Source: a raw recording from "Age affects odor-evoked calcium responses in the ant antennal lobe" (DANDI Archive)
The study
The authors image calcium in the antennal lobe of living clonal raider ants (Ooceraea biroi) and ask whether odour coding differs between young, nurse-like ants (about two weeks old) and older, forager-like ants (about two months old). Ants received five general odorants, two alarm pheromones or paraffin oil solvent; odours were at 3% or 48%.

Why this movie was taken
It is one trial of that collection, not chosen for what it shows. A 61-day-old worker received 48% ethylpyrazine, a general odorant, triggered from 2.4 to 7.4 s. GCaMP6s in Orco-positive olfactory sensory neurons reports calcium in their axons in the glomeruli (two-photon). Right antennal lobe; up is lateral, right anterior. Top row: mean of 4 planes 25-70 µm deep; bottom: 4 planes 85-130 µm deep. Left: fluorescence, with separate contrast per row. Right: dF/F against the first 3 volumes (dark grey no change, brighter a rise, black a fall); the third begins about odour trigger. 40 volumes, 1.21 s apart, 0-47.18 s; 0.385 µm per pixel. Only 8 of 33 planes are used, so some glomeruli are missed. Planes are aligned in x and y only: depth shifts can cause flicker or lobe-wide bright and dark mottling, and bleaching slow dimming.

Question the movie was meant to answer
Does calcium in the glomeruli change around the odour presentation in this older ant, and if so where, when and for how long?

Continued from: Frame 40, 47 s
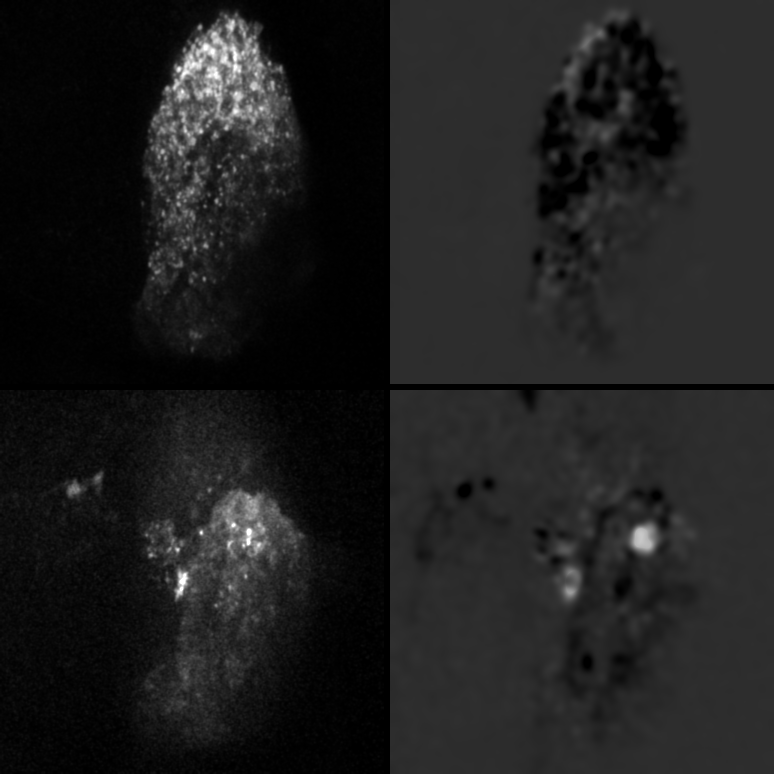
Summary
Odorant receptors working with Orco depolarise antennal sensory neurons. Spikes then carry calcium into their terminals, and axons sharing a receptor typically converge on one glomerulus, so GCaMP6s here maps the antennal lobe's input. At 0-5 s the terminals showed no convincing response. From about 6 s, terminals at the posterior edge of the deep lobe brightened, steeply by 7 s, and peaked near 8.5 s, just after the odour pulse. A second deep site, in the lateral lobe, appeared at 8-10 s, grew until about 22 s and stayed near a plateau (dF/F about 100% averaged over the site) to 39 s. The posterior site was still near its peak at 16 s, weakened after 22 s and almost vanished by 40 s. At 41 s the tissue returned close to its early planes: the posterior signal came back to about half its peak, while the lateral one lost almost a third and then partly recovered. Depth therefore shaped both time courses, exaggerating the late posterior fade and probably raising the lateral plateau. Both sites remained above baseline at the end. Other brightening, such as the medial patch at 12 and 23 s, came and went with movement.

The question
The movie answers partly. Calcium does rise around the odour, at two compact deep sites: posterior from about 6-7 s, and lateral from 8-10 s, after the valve closed at 7.4 s. Both last to 47 s. The frames at 12, 23, 33 and 47 s show them against the flat map at 0 s; no discrete superficial response emerged. The posterior site's timing alone fits an odour response best, but another ethylpyrazine trial in the same ant favours the lateral one. There the lateral glomerulus responded in the matching place from about 8 s, more strongly, and stayed high to the end, while the posterior spot, visible in the planes, did not rise. So the lateral response is probably evoked by ethylpyrazine, and the posterior one may be spontaneous or variable, or missed there through a small depth difference. In a propionic acid trial of this ant the posterior site gave no early rise; a patch near, but not exactly at, the lateral position rose slowly, flickered with depth and was lost by the end. The lateral site's odour specificity is therefore unproven, and no solvent trial was compared. True durations are uncertain, and eight planes may miss other glomeruli.

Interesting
1. The lateral terminals load later than the posterior ones but hold calcium better. Receptors differing in sensitivity or adaptation, or presynaptic inhibition, could cause this; in flies GABA receptors on sensory terminals shorten responses to intense odour (PMC4994068). I am fairly sure the onsets differ, less sure about the decays, because depth shifts affect the two sites in opposite directions, and unsure why. Repeated trials, a concentration series and blocking GABA receptors would test it.

2. Calcium outlasts the valve by about 40 s, longer than GCaMP6s decay should explain. Odorant may linger, or receptors may keep firing: in flies, sensory terminal calcium stays high throughout a two-minute stimulus (PMC6581506), and intense pulses leave firing that outlasts them (PMC4994068). Persistence at the lateral site recurs in the second ethylpyrazine trial, but structure moving into the planes adds to it here. Tracking depth through all 33 planes, measuring odour at the antenna and recording from sensilla would separate these.

3. Posterior activity forms a crescent or ring around a resting-bright spot at 33 and 47 s. One glomerulus with a high-baseline core, perhaps from dense or tonically active axons, could produce this; movement also shapes it, so confidence is low. Finer depth sampling, a calcium-insensitive label and longer baselines would test it.

